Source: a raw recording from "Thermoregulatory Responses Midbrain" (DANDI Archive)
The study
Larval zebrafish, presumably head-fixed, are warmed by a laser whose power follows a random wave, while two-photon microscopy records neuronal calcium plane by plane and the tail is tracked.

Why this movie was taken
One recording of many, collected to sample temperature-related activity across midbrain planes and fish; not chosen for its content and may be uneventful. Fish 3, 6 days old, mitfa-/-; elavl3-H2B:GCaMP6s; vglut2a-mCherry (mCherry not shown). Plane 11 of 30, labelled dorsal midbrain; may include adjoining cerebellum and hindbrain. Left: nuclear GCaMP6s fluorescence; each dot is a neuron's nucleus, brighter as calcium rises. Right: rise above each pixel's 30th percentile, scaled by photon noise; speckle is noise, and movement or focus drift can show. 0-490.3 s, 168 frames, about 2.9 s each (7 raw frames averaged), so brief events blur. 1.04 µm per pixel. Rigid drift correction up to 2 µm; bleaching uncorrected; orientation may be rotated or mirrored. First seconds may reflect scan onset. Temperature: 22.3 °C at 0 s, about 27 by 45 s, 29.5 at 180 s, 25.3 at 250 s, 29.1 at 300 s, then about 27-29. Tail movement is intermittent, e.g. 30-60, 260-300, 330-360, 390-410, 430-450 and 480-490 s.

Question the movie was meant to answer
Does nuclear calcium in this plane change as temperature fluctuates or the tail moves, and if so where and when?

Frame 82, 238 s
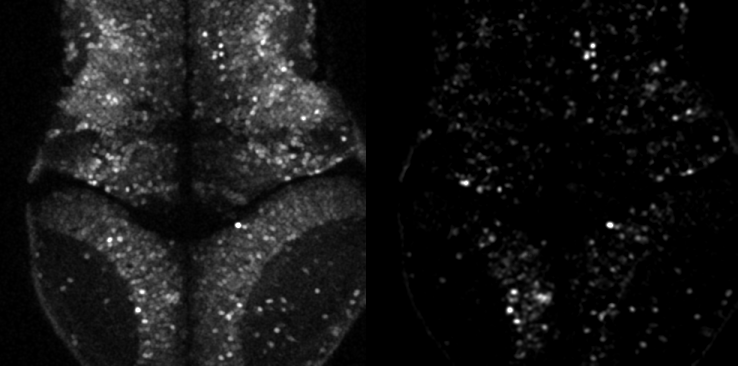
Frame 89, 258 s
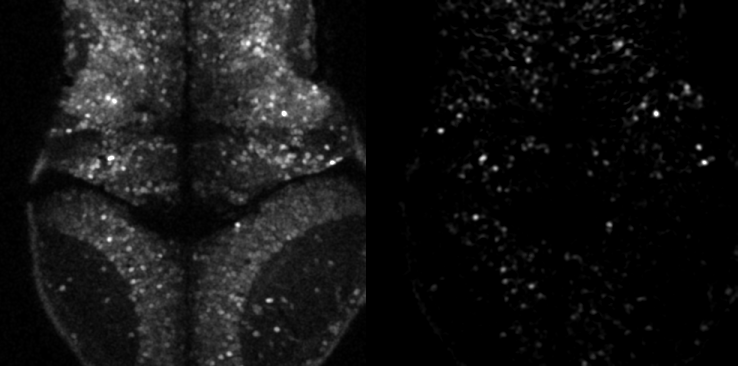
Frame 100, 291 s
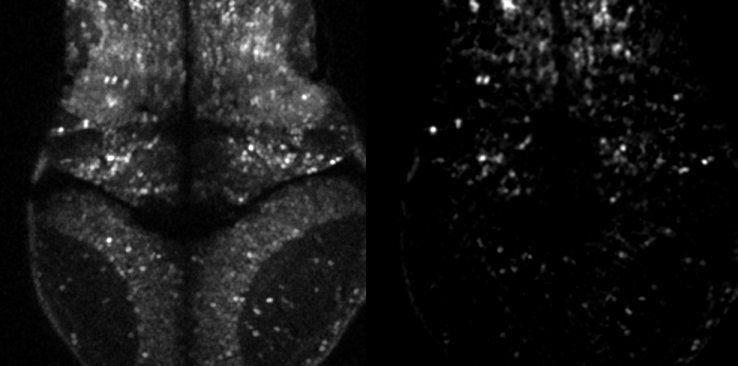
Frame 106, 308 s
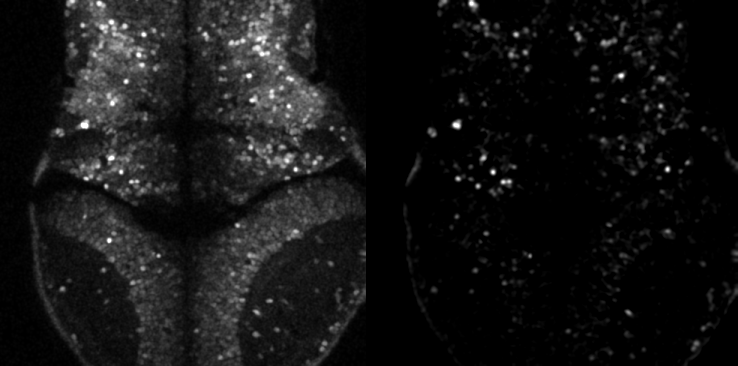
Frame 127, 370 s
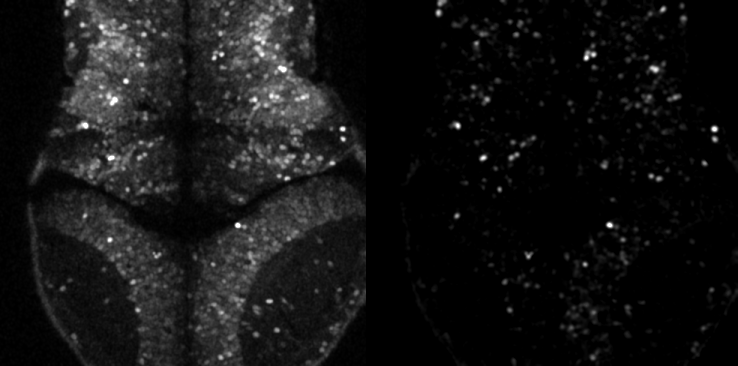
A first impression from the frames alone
Fixed three-to-four-cell hindbrain constellation re-ignites for minutes without a mirror partner. Frames: the same tight arrangement of nuclei recurs at 208, 238, 250, 370, 390 and 476-479 s, weakly at 420 s, with no equally strong group across the midline. At 238, 250 and 390 s the same four-nucleus layout is recognisable. It is not seen as a group in the sampled frames before about 200 s. Several occurrences have no listed tail movement. Correction to my notes: the spots at 279 and 294 s lie about one nucleus nearer the midline, where the movement-period columns appear, so I may have merged two groups. Inference: a small recurrent or commonly driven module carrying an internal, sensory or postural state rather than swim commands. Slow axial drift could explain the late first appearance, but not the repeated on-off cycles by itself.

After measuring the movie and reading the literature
One-sided hindbrain cell group, sometimes with falling temperature
In one young zebrafish, four neighbouring nerve cells on one side of the hindbrain lit up together in eight episodes after 200 seconds; seven of these came as temperature was falling, but only four of ten falls set the group off, so what drives it is not settled.

The group is real; what drives it is not established. Four nuclei in a patch about 15 µm across, some 30-35 µm to one side of the hindbrain midline, brighten together in eight episodes after 200 s, joined loosely by a fifth. One has the most tightly coupled neighbourhood of 894 candidate nuclei, in the whole movie and in each part after 205 s, but not before. Tight neighbourhoods are not rare: 25 of 894 score above 0.5. The first reader's dates hold, with two corrections: the group flickers weakly at about 135-145 and 157 s, and the spots at 279 and 294 s are mostly a separate medial nucleus. None of 20 nuclei in the mirror box follows it, though another depth could hide a partner.

Could processing have made it? Seven raw frames were averaged, which blurs onsets and can inflate synchrony within 3 s, but cannot place four separate nuclei in repeated episodes lasting several frames. Baseline scaling affects only the right panel; I used the left. Smoothing could leak between the closest pair, not across all four. Focal drift is the real concern: its index correlates with the group (r=0.48) and may contribute to the late start. It does not explain the cycles, since neighbours stay near level in the chosen pairs and members remain correlated after removing focus, temperature change and tail (0.32-0.78).

The first reader proposed an internal, sensory or postural state. The best single lead is falling temperature. Seven of eight episodes occur with temperature lower than 15 s before, and the whole-movie correlation (r=-0.50) belongs to a scan of 32 regressors whose best value survives correction. Against it, only four of ten falls drove the group, the first 200 s show no relation, one episode came without a fall, and the later half alone is not significant after correction (p=0.09). The apparent suppression during tail movement largely vanishes once temperature change is removed.

Such tuning is ordinary here: 8-9% of candidate nuclei in this plane pass the single test with the same sign, and one of three other dorsal movies has clear compact hindbrain groups of this sort, on both sides. The depositing paper already describes neurons driven by cooling and by colder temperature, the latter mainly in hind- and midbrain. What remains new is one small one-sided example in one fish. Eye position was not recorded, so an oculomotor population is untested. Neighbouring planes, the mCherry channel and eye tracking would be needed to decide.

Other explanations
1. Spontaneous or internal-state assembly overlapping some temperature falls (30%). For: 6 of 10 falls missed, late start, later half not significant, co-variation left after regression. Against: corrected whole-movie p.

2. Eye-position or turning-bias population, one-sided (15%). For: laterality; autocorrelation falls to 0.21 by 9 s. Against: no strong opposite-phase partner in the mirror box (minimum r -0.25). Untested: eyes not recorded.

3. Suppression by tail movement or arousal (10%). For: r=-0.43 after 205 s; tail and temperature change correlate at 0.55. Against: tail given temperature change only -0.17.

4. Axial drift as the whole cause (5%). For: focus index r=0.48 overall; texture moves from early-like to late-like between about 80 and 223 s, so the late start may be partly drift. Against: neighbours flat, members dissociate, co-variation survives removing focus.

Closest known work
Nearest: PMC10310322, opened. Same: same dataset; neurons driven by cooling or lower temperature, cold-excited ones mainly in hind- and midbrain, others gated by swimming. Differs: classes pooled across fish, no local tight group followed over minutes. Left as new: one four-nucleus, one-sided example in one fish.

PMC10171858, opened. Same: one-sided, persistent, temperature-dependent hindbrain ensembles with positive coupling on the same side. Differs: a turning region of hundreds of neurons alternating left and right, at steady temperatures.

PMC6936144, opened. Same: one-sided eye-position neurons, with a cluster about 40 µm lateral in rhombomeres 7/8. Differs: eye movements, not measured here.

PMC5608914 (self-oscillating hindbrain population), search abstract only.

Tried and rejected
Merging the 279/294 s spots with the group: mostly a different medial nucleus, r=-0.01. Nucleus (34,205) as a member: r=0.12. In-plane shift or blurred frames as cause: r=0.06 and 0.14. Instantaneous temperature slope: r=-0.03 at zero lag. Mirror partner: none in this plane. Temperature link replicating in the later half: not after correction, p=0.09. Positive control: the same correlation finds tail-following nuclei at r up to 0.68.

